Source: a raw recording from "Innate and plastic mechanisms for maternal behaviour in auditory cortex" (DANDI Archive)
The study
The authors image calcium in excitatory or inhibitory neurons of the auditory cortex of female mice while playing pure tones, pup distress calls, or calls morphed to be faster or slower. They ask how much of the cortex's sensitivity to pup calls is innate and how experience with pups and oxytocin shape it.

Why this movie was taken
It belongs to the baseline set, from a pup-naive virgin female (mouse NV47, C57BL/6) before co-housing with a mother and litter. In vivo two-photon imaging of a calcium indicator (type not recorded) in inhibitory neurons; a cell brightens as calcium rises with firing. Calls with changed intervals between syllables were played, but sound times are not stored, so brightening cannot be tied to a particular call. The session name suggests a set based on call 71b, listed as a prototype; its numbers are unexplained. One grey panel, 232 frames, 0 to 59.14 s, at about 3.9 frames per second, cut from the middle of a longer recording. Running mean of 3 frames (0.8 s) and light spatial smoothing; fixed contrast; no motion or bleaching correction. Scale not recorded.

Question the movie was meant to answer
Do inhibitory neurons in a naive female change in brightness while tempo-morphed pup calls are played, and which cells, when and how strongly?

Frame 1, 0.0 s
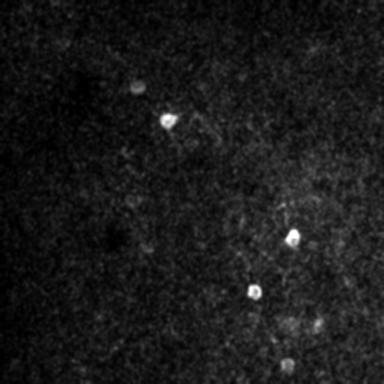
Inhibitory neurons in the auditory cortex of a living, pup-naive female are scattered thinly through this plane, as expected for a class that makes up only about a tenth to a fifth of cortical neurons. The excitatory cells between them are present but unlabelled. In cortex generally, sound reaches interneurons through thalamic and local excitatory inputs; their spikes open calcium channels, and the GABA they release limits how strongly and how long neighbours fire. That control of timing is why calls with altered syllable intervals are a useful probe: the question is whether these cells respond before any maternal experience. Pup-call syllables usually come several per second, so the indicator and the 0.8 s averaging would merge them into one slower rise.

At this moment three cell bodies are bright, and several others are faint. The bright ones have dimmer centres, consistent with indicator kept out of the nucleus, a sign of healthy cells. Short pieces of process, probably dendrites, lie near two of them, and the darker patches may be blood vessels. Strong brightness could mean ongoing firing or simply more indicator, while faint cells may be quiet, weakly labelled or partly out of focus. One frame gives only a starting level; changes from it will report activity.

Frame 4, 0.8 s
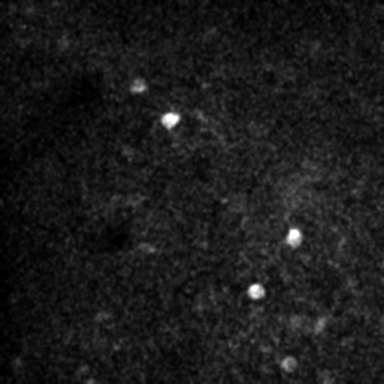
The labelled tissue brightens as a whole and then starts to fade, probably the end of a shared calcium rise already under way when the clip opens. The haze beyond the upper of the two lower bright cells gains about 18% by 0.3 s and is below its starting level by 0.8 s; the lower of the three bright cells gains and loses about a tenth, and the curved process beside the uppermost bright cell brightens and fades with them. The haze is probably the fine dendrites and axons of labelled neurons, too thin to resolve. The dark patches, probably vessels, brighten far less than the tissue around them, so stray light or a gain change is unlikely.

The cortex also moves: all the labelled cells shift together by a small fraction of a cell width, and the dim centres of the bright cells fill in. A change of depth could hide thin dendrites, so the fading mixes calcium clearance with movement. Running, grooming or small twitches commonly move the brain in awake mice, though no cause is visible here. Changes from the first frame can therefore report activity or movement, and the brightest cells are near saturation.

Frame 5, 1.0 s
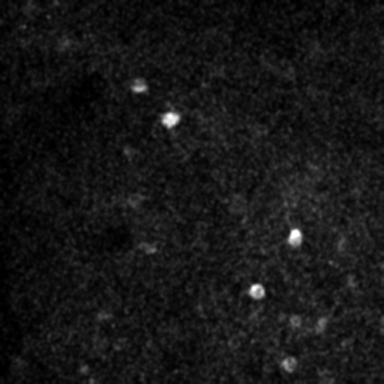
The shared rise is now clearing quickly: the haze loses about a fifth of its brightness in a quarter of a second, the curved process is almost gone, and the lower of the three bright cells dims by about 15%. Calcium in thin neurites can fall fast because they have much membrane, and so many pumps, for little volume. Movement contributes, because the labelled cells are now displaced sideways the furthest so far, still by well under a tenth of a cell width. The dim centre reappears in that lower cell and a fainter neighbour shows its ring more clearly. Indicator protein could not plausibly leave a nucleus in that time, so the optical plane, or the blur from averaging, has changed.

The dimmer cell beside the uppermost bright one behaves differently, and has gained about half its brightness over the first second. The gain lies mainly along one edge, as a crescent, so a changed slice through uneven cytoplasm could produce it, but a small calcium rise is possible. Because neighbouring frames share data, only a rise lasting several frames without displacement would be good evidence of firing.

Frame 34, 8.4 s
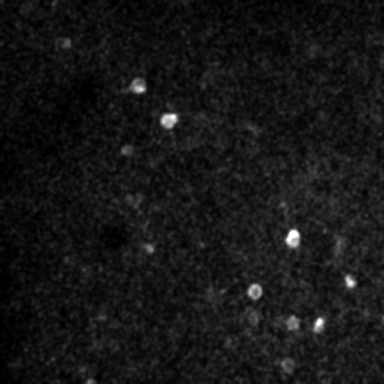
Two inhibitory neurons at the side of the lower group now show the first convincing calcium rise in individual cell bodies, probably from a burst of spikes. Both are faint at 7.2 s and four to five times brighter at 8.4 s, the inner one leading by about a quarter of a second, while the ring-shaped neuron near them gains only about a quarter and keeps its dim centre, and the lowest ring does not brighten. The tissue jolts slightly near 7.2 s, but a depth change large enough to reveal two bright cells should have altered those rings too, so movement alone is a poor explanation. The outer of the two cells also brightened weakly around 4.4 s, but that is too small to call.

Smaller rises appear at 8.4 s in the dimmer cell beside the uppermost bright one, now lit across more of its body, in the brightest lower cell and in a few faint cells. Near-simultaneous onset in separated cells suggests shared input, perhaps a call, though arousal or running also recruits cortical interneurons. The uneven response may reflect different interneuron subtypes or tuning. Whether the rise lasts will be the next test.

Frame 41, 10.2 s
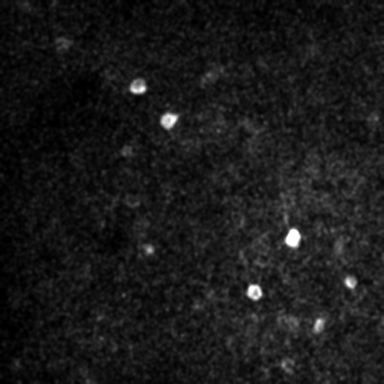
Activity spreads from the early pair to other inhibitory neurons. The outer cell of the pair holds its calcium, as bright at 10.2 s as at 8.4 s after a small dip, which suggests that it keeps firing. The inner, elongated cell falls by about a third by 9.5 s as pumps and exchangers clear calcium, then partly recovers. The ring-shaped neuron stays nearly flat until 9.2 s and then almost doubles by 10.2 s around a smaller but still dim centre. The dimmer cell beside the uppermost bright one gains over 40% in the same interval, and the brightest neuron fills in, though saturation hides the size of its rise.

The haze around these cells also grows by about a third, as it would if labelled dendrites and axons across the area were filling with calcium. Local input to many interneurons at once, from a sound or from arousal, would explain this; one inhibitory cell releasing another is possible but untested. The tissue barely shifts sideways over these two seconds, so movement explains little of the somatic rises. A slight depth change could still help the process beyond the brightest cell to look longer.

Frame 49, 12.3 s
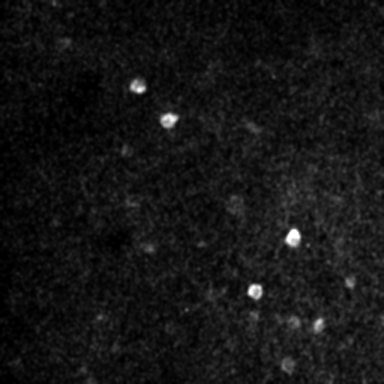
The shared rise peaks and then fades. The ring-shaped neuron and the dimmer upper cell reach their maxima at about 10.8 to 11.0 s, with the haze at its strongest at 10.5 to 11.0 s. The haze is almost back to its earlier level by 12.3 s, while the two cell bodies lose only about a quarter, as expected if thin neurites clear calcium faster than somata and the indicator releases it slowly.

The curved process beside the upper bright cell lights up at 11.3 to 11.8 s, just behind the haze, and vanishes. It also shone with the haze at the start of the clip, so it is probably a labelled dendrite or axon sharing the same calcium rise. The tissue shifts sideways slightly at 11.0 to 11.5 s, and other fine branches appear near the ring-shaped neuron, so a change of depth may help to reveal it.

The outer cell of the early pair dims to about a third by 11.8 s. Its partner falls until 11.5 s and then recovers by more than half, but the lowest ring and a faint cell body also sharpen then, so another burst is not secure.

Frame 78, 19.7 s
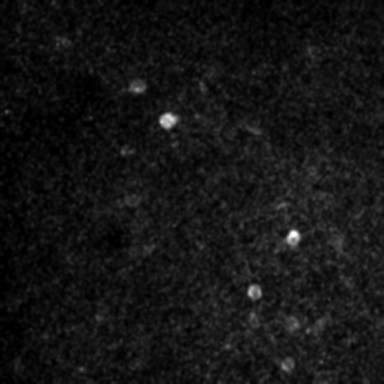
The inhibitory cells settle toward a quieter state, and the brightest neuron of the lower group may then begin firing again. From 12.3 to about 18.4 s this neuron falls from near-saturation to moderate brightness, exposing a dim nucleus, while the ring-shaped neuron and the uppermost cell also dim over several seconds. The early pair sinks almost into the background, its inner member mostly by 13.6 s, so that cell's partial recovery was not sustained. The lowest ring changes little, and the bright upper cell stays bright. This selective loss argues against bleaching or movement alone and fits calcium clearance as firing slows. Some of the brightest neuron's earlier strength therefore probably came from activity, not just abundant indicator.

By 19.7 s the same neuron brightens again, strongest on one side of its cell body, with only a slight rise in the ring-shaped neuron. A new burst is plausible, but a nearby process also becomes clearer, so a depth change could contribute.

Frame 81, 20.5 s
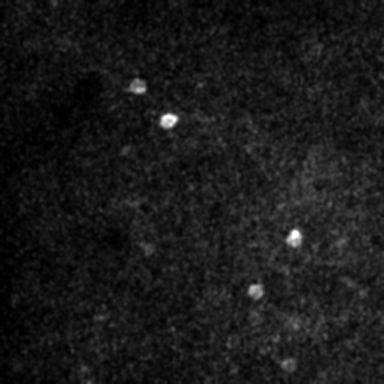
A second tissue-wide rise begins, and the brightest neuron of the lower group takes part. Haze beyond this neuron strengthens by more than a third from 19.7 to 20.5 s, and the background over the whole field rises with it. The uppermost cell gains about three quarters as it rounds out, the upper bright cell gains a fifth, and the ring-shaped neuron rises by about a quarter before easing. The brightest lower neuron continues the climb that began about 1 s before the haze, another quarter over this interval. A shared calcium rise in cell bodies and labelled neurites explains this better than a change of depth, which should dim some structures while revealing others.

The cortex does begin to move: the cells shift slightly sideways, the ring-shaped neuron loses its clear centre and the upper bright cell gains one, as nuclei at different depths would do. Movement therefore affects the shapes more than it explains the general brightening. The early responding pair stays faint, so the wave near 8 s, which they led, is not repeating. This rise instead resembles the later phase of that activity, near 11 s, when haze, ring-shaped neuron and uppermost cell rose together.

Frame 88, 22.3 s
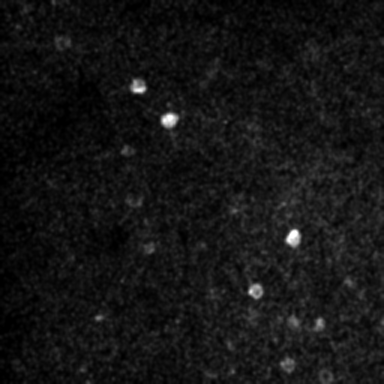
The shared rise passes its peak, with the fine processes leading and the cell bodies following. The haze and the curved process beside the upper bright cell are both brightest at 21.0 s and have faded by 22.3 s. The ring-shaped neuron peaks at about 21.2 s, and the uppermost cell and the brightest lower neuron not until about 21.8 s. Thin neurites load and clear calcium quickly, while a larger cell body integrates and holds it longer. The repeat about 10 s after the previous event suggests a recurring input.

The uppermost cell responds strongly, gaining about half again over this interval before it begins to fall. The brightest lower neuron is near saturation but still measurably brighter than at 20.5 s, so its second calcium rise is now likely.

The cortex also moves: the cells shift sideways by up to about a tenth of a cell width at 21.0 s and return by 22.0 s. Rings with dim centres near the lower edge and between the ring-shaped neuron and the lowest ring become clearer as it settles, so those faint somata may be entering focus rather than firing. Movement may sharpen the curved process too, but it need not explain the wider rise.

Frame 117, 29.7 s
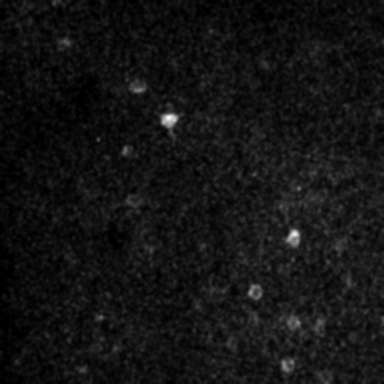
Calcium clears from three inhibitory neurons after their shared active period. The brightest lower neuron falls to less than half by 24.8 s and to about a third by 28.4 s, exposing a darker nucleus. The uppermost cell loses about three quarters within the first 2.5 s and stays faint. The ring-shaped neuron also falls to about half, reaching its lowest level near 29 s. The upper bright cell loses only a little and the lowest ring stays visible throughout, so neither bleaching nor a general loss of focus explains the fall.

The cortex moves sideways near 28.4 to 28.7 s by almost as much as it did at 21.0 s, yet neither the strong haze nor the curved process appears. Movement of that size is therefore not enough to produce them, which supports a calcium rise in neurites as their main cause at 21 s. Faint rings near the lower edge and on the side of the upper cells had sharpened for about a second around 27.4 s, probably by entering focus.

From 28.9 s the lower neuron brightens again, nearly doubling by 29.7 s, mostly at one end. It begins as the tissue returns from that shift, so renewed firing is plausible but not yet secure.

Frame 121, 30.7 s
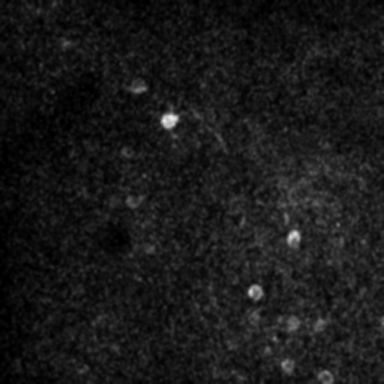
The third repeat of the tissue-wide rise begins about 10 s after the last. From 29.7 to 30.7 s the haze grows by more than 40%, the background across the whole field by more than a quarter, and the curved process beside the upper bright cell returns. The ring-shaped neuron gains about half as its dim centre partly fills, and the upper bright cell gains about 15%. The cells hold nearly the same sideways position throughout, so the rise starts without detectable lateral movement. Calcium entering labelled dendrites and axons, together with some cell bodies, is the better explanation.

The brightest lower neuron had started about 1.5 s earlier and does not gain further: it keeps a bright cap, then eases slightly, and a dim area, probably its nucleus, shows toward the opposite end. A short process, probably its dendrite, emerges beyond the cap. The uppermost cell, a strong participant near 21 s, has not joined, so the same recurring drive recruits different cells on different cycles. A ring-shaped soma sharpens at the lower edge while the lowest ring softens slightly, so a small change of depth may still accompany the rise.

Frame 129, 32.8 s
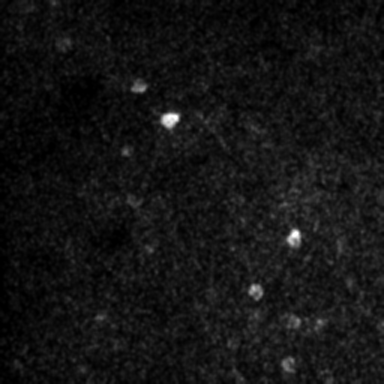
The third shared rise peaks and clears, now including the brightest lower neuron. The haze and the ring-shaped neuron peak together at about 31.0 to 31.2 s; the ring then loses about a third by 32.8 s, a calcium transient lasting about 2 s. The brightest lower neuron gains more than half by 31.5 s and stays high through 32.8 s, after the haze has returned to its earlier level. This difference suggests that the cell body fires longer, or clears more slowly, than the surrounding neurites.

The curved process reaches its brightest at 31.7 to 32.0 s and then fades, again slightly behind the haze. The tissue reaches its largest sideways shift at the same moment, still only about a tenth of a cell width, and small spots, perhaps processes cut across, appear near the lowest ring and vanish. Movement probably sharpens these details. However, the process was already brightening before the shift began, so movement is unlikely to be its only cause. In auditory cortex generally, sounds can trigger brief whole-body twitches (PMC13326863), so a response and a small movement may arrive together. The uppermost cell rises only slightly.

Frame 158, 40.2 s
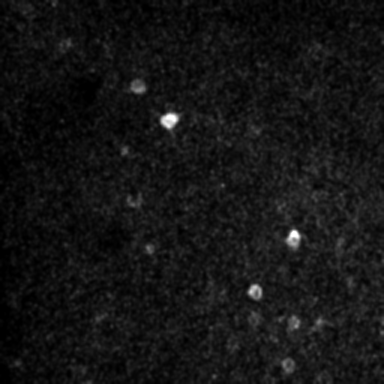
The brightest lower neuron completes another probable cycle of firing, calcium clearance and renewed firing. Its cell body fades from 32.8 s to little more than half by 36.4 s, shows a small bump near 38 s, and then gains about 60% between 38.9 and 40.2 s around a small dark nucleus. The ring-shaped neuron keeps its clear centre and nearly steady cytoplasm through that last rise, and the haze stays low, so a depth change alone is a poor explanation. A sideways shift near 38.9 s slightly weakens the timing.

The ring-shaped neuron has its own rise earlier, gaining about half between 33.8 and 34.8 s and losing much of it by 35.8 s. The haze and the curved process strengthen only faintly then, so this is a more local event, between the tissue-wide rises near 11, 21 and 31 s.

The lower neuron's rises now fall near 10, 20, 30 and 40 s, with the last two tissue-wide rises following about a second behind its onset. Such regular spacing suggests a repeated input, perhaps the calls, although sound times are missing and a slow internal rhythm could do the same. The early responding pair stays faint, so whatever recurs does not recruit them reliably.

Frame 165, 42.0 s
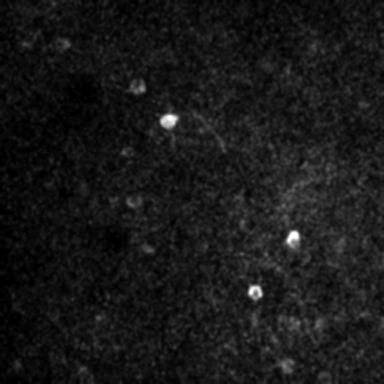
The tissue-wide rise returns on schedule, and the ring-shaped neuron joins it about 2 s after the brightest lower neuron began. The haze starts to grow at about 40.7 s and is almost half again as bright by 42.0 s, with the background across the whole field rising too. The ring-shaped neuron holds nearly level until 41.5 s, then gains about a third by 42.0 s with its dim centre still clear. The lower neuron stays high and near saturation at its cap, so its firing cannot be followed closely.

The curved process beside the upper bright cell emerges with the haze, as it did near 11, 21 and 31 s. This time the cells hold their position to within a hundredth or two of a cell width, which is the best evidence so far that the process and haze report calcium in labelled neurites rather than sideways movement. A purely vertical shift remains possible, since small somata between the two lower rings blur, but it would have to brighten tissue almost everywhere.

A spacing of about 10 s suggests a repeated external input; the calls are the obvious candidate, but their times are not stored. The uppermost cell and the early pair do not join.

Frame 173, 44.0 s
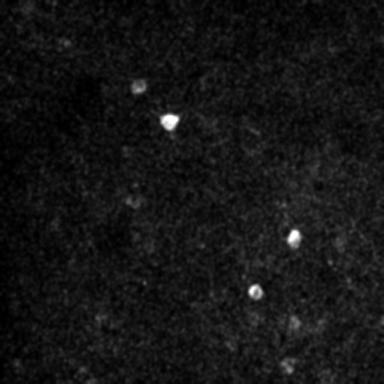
The fourth repeat peaks and clears, and it includes a clear calcium transient in the ring-shaped neuron. The ring gains over 10% more to peak at 42.5 s, well over half above its level at 41.0 s, then falls by about a fifth by 44.0 s as its centre partly fills. The haze peaks at 42.2 to 42.5 s and is back to its earlier level by 44.0 s.

Part of the haze sharpens from 42.2 to 43.0 s into a thin, slightly beaded process that seems to run from the brightest lower neuron's cap and branch away from it, probably a dendrite. That neuron's own arbor therefore supplies some of the local signal, but the background also brightens far from it, so other labelled neurites must contribute.

By 44.0 s only a short stub remains, although the cell body stays bright, and the curved process beside the upper cell fades over the same second. Both fade with the haze while the tissue is almost still until a small shift near 44.0 s, so faster calcium clearance in thin neurites is a good explanation, with depth as a rival. The upper bright cell gains more than a quarter and becomes more triangular, which could mix activity with a changed slice.

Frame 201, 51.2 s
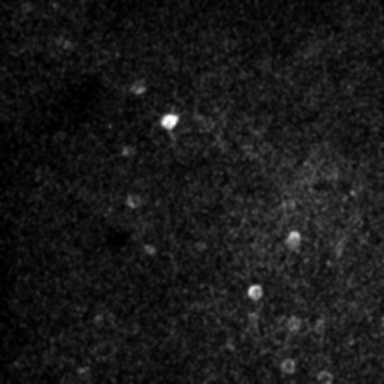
The brightest lower neuron fires once more, clears, and is then late for the next tissue-wide rise. Near 45 s it gains about 30%, together with the uppermost cell, while the ring-shaped neuron is falling and the haze stays low, so these cells can be driven separately. The lower neuron then drops to less than a third of that peak by 50.4 s. The upper bright cell fluctuates but stays bright, so bleaching does not explain the fall.

The haze starts to grow at about 50.2 s and is about half again as bright by 51.2 s, with the background of the whole field rising as well. This is the fifth such rise since the opening one, again about 10 s after the last. The curved process begins to reappear and the ring-shaped neuron gains about half from 49.9 to 51.2 s. The cells hold their sideways position, so movement of that kind is not the cause, though a ring-shaped soma sharpening at the lower edge leaves room for a small depth change.

The lower neuron recovers only modestly, to about two fifths of its earlier peak. The recurring drive therefore reaches the neurites and the ring-shaped neuron reliably, but not this cell with equal strength or timing each time.

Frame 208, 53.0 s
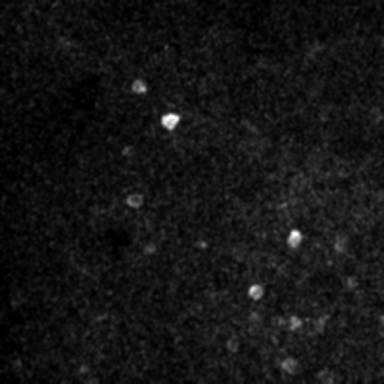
The fifth repeat of the tissue-wide rise peaks and clears. The haze is strongest at 51.5 to 52.0 s, the curved process beside the upper bright cell at 51.7 s, and both are nearly back to their earlier level by 52.7 s. The ring-shaped neuron gains a little more, peaks at about 52.2 s and loses a quarter by 53.0 s, the same brief transient as near 42 s. The tissue holds still through the peak and shifts sideways only at 52.7 to 53.0 s, after the process has gone. The order therefore favours a calcium rise in neurites that a small movement follows, and not movement bringing the process into view.

Events near 0.3, 11, 21, 31, 42 and 52 s now form a regular series about 10.3 s apart. A repeated stimulus would produce such timing, and sound-triggered twitches could explain the trailing shift, but neither sound nor behaviour is recorded here.

The lower neuron rises by over a third to 52.0 s, dips, and recovers, still far below its earlier peaks. The uppermost cell rises by more than half by 53.0 s, and faint somata sharpen as the tissue shifts, so these later changes are harder to assign.

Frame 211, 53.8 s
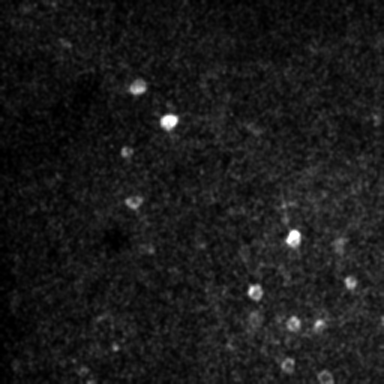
Several inhibitory neurons fire together, outside the 10 s series. Within 0.8 s the small outer soma beside the lower group more than triples in brightness, the elongated soma nearer the lower edge and a faint cell below the upper bright cell rise about two and a half times, the uppermost cell gains two thirds and the brightest lower neuron more than half. The outer and elongated somata occupy the positions of the pair that led the wave at 8.4 s, so that pair is active again. The lowest ring and the upper bright cell change by only about a tenth and the ring-shaped neuron by about a quarter, so a general change of focus cannot explain such large, selective rises. The haze grows by a quarter, but the curved process stays absent. This looks like a different pattern of recruitment, perhaps spontaneous arousal or a different input.

Movement still plays a part. The tissue returns from its small sideways shift over the same interval, and several faint cells, including the soma at the lower edge, sharpen into rings with dim centres. Steadier tissue or nuclei entering the plane could add to their brightening, and focus may sharpen the beaded process beyond the lower neuron's cap.

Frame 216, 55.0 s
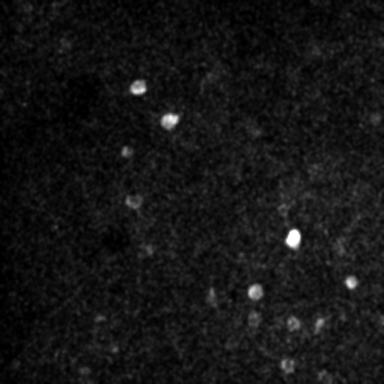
The joint rise peaks and begins to clear at different times in different cells. The elongated soma peaks first, near 53.8 to 54.0 s, and loses over a third by 55.0 s. The small outer soma and the faint cell below the upper bright one peak at 54.3 to 54.5 s; the outer soma reaches near-saturation before easing. The brightest lower neuron and the uppermost cell peak last, at about 54.8 s, and the lower neuron stays near saturation at 55.0 s as the process beyond its cap fades. Staggered peaks fit separate bursts and clearance in each cell better than one shift of the optical plane, and the cells now hold an almost constant sideways position.

The same outer and elongated somata rose with these cells near 8 s, again between two of the tissue-wide events. They seem to share an input separate from the one that repeats every 10 s.

The haze falls by about a fifth over this interval and the ring-shaped neuron changes little overall. The upper bright cell dims by a quarter and the ring at the lower edge blurs, so a small change of depth may accompany the fall. Saturation hides the true peak of the lower neuron.

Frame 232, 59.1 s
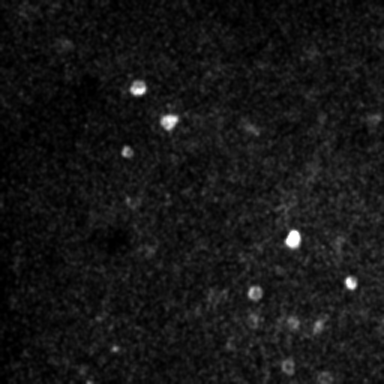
Several inhibitory neurons probably fire together again just after a brief lull. From 55.0 to 56.3 s calcium falls in the brightest lower neuron, the small outer soma beside it, the elongated soma nearer the lower edge, the uppermost cell and the faint cell below the upper bright one. All five then brighten together from about 57.1 s and are brightest at 58.1 to 58.9 s; the outer soma, more than three times brighter than in the lull, nears saturation. The ring-shaped neuron and upper bright cell rise less, and the curved process stays absent, so movement alone is a poor explanation, although the outer soma's dim centre at 56.3 s suggests some depth shift.

The same set rose at 53.8 s, and at 8.4 s the outer and elongated somata led it. These cells therefore act as a group, and all three joint rises start between the tissue-wide events of the 10 s series. The process from the lower neuron's cap lengthens by 58.4 s, then fades while its soma stays bright; dendritic calcium and focus could both contribute.

These naive inhibitory neurons thus show selective, shared activity, but without sound times a pup-call response remains unproven.

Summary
In cortex generally, inhibitory neurons release GABA that limits how strongly and how long neighbours fire; their spikes admit calcium, which the indicator reports slowly. Here these cells take part in two patterns. In the first, the haze of fine labelled processes, a curved process beside the upper bright cell and usually the ring-shaped neuron brighten together near 0.3, 11, 21, 31, 42 and 52 s, for about 2 s each time. The background rises by about a third while vessels stay dark, so stray light is not the cause. In the second, two cells beside the lower group, the brightest lower neuron, the uppermost cell and a faint upper cell rise together near 8, 54 and 58 s, between those events. The brightest lower neuron also rises near 20, 30 and 40 s, starting about 1 to 2 s before the tissue-wide rise, and clears over several seconds. The upper bright cell stays comparatively steady, so bleaching cannot explain the falls. Small movements alter nuclei and fine processes, and saturation hides the brightest peaks.

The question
The movie answers this partly. Naive inhibitory neurons do change calcium, and the tissue-wide rise repeats every 40 frames or so (about 10.3 s). In three other tempo-morph recordings, one from this mouse and two from other naive females, field brightening taken together also favours the same phase of a 40-frame count from the start of recording, though it is weak in one. That is what a fixed trial schedule would give, so a response to the calls, or to movement they trigger, is likely but unproven; nothing links a rise to a particular tempo. The ring-shaped neuron follows the series most regularly, peaking at 0.3, 11.0, 21.2, 31.2, 42.5 and 52.2 s. The brightest lower neuron varies, moderate at 30.7 s and saturated at 59.1 s. Strength is only relative, and onsets are blurred by 0.8 s averaging.

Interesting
1. The recurring rise is probably calcium in labelled dendrites and axons. A sideways shift at 28.7 s, nearly as large as at 21.0 s, brought neither haze nor curved process, and near 42 s both appeared with the tissue still. The recurrence is secure, its cause is not: sounds can evoke brief whole-body twitches (PMC13326863), and depth shifts of a few micrometres affect small structures more than somata (PMC7318612). Stored sound times, body video and silent trials would separate these.

2. The early pair joins only near 8, 54 and 58 s, outside the repeating series. Selective grouping is fairly secure; arousal, a shared subtype or tuning are guesses. Pupil tracking and subtype labelling of the same cells would test them.

3. The haze and curved process clear within about a second while cell bodies stay bright for longer. Faster clearance in thin neurites is likely, though focus may contribute on cycles with movement. Fast volumetric imaging with a calcium-insensitive red marker would distinguish them.

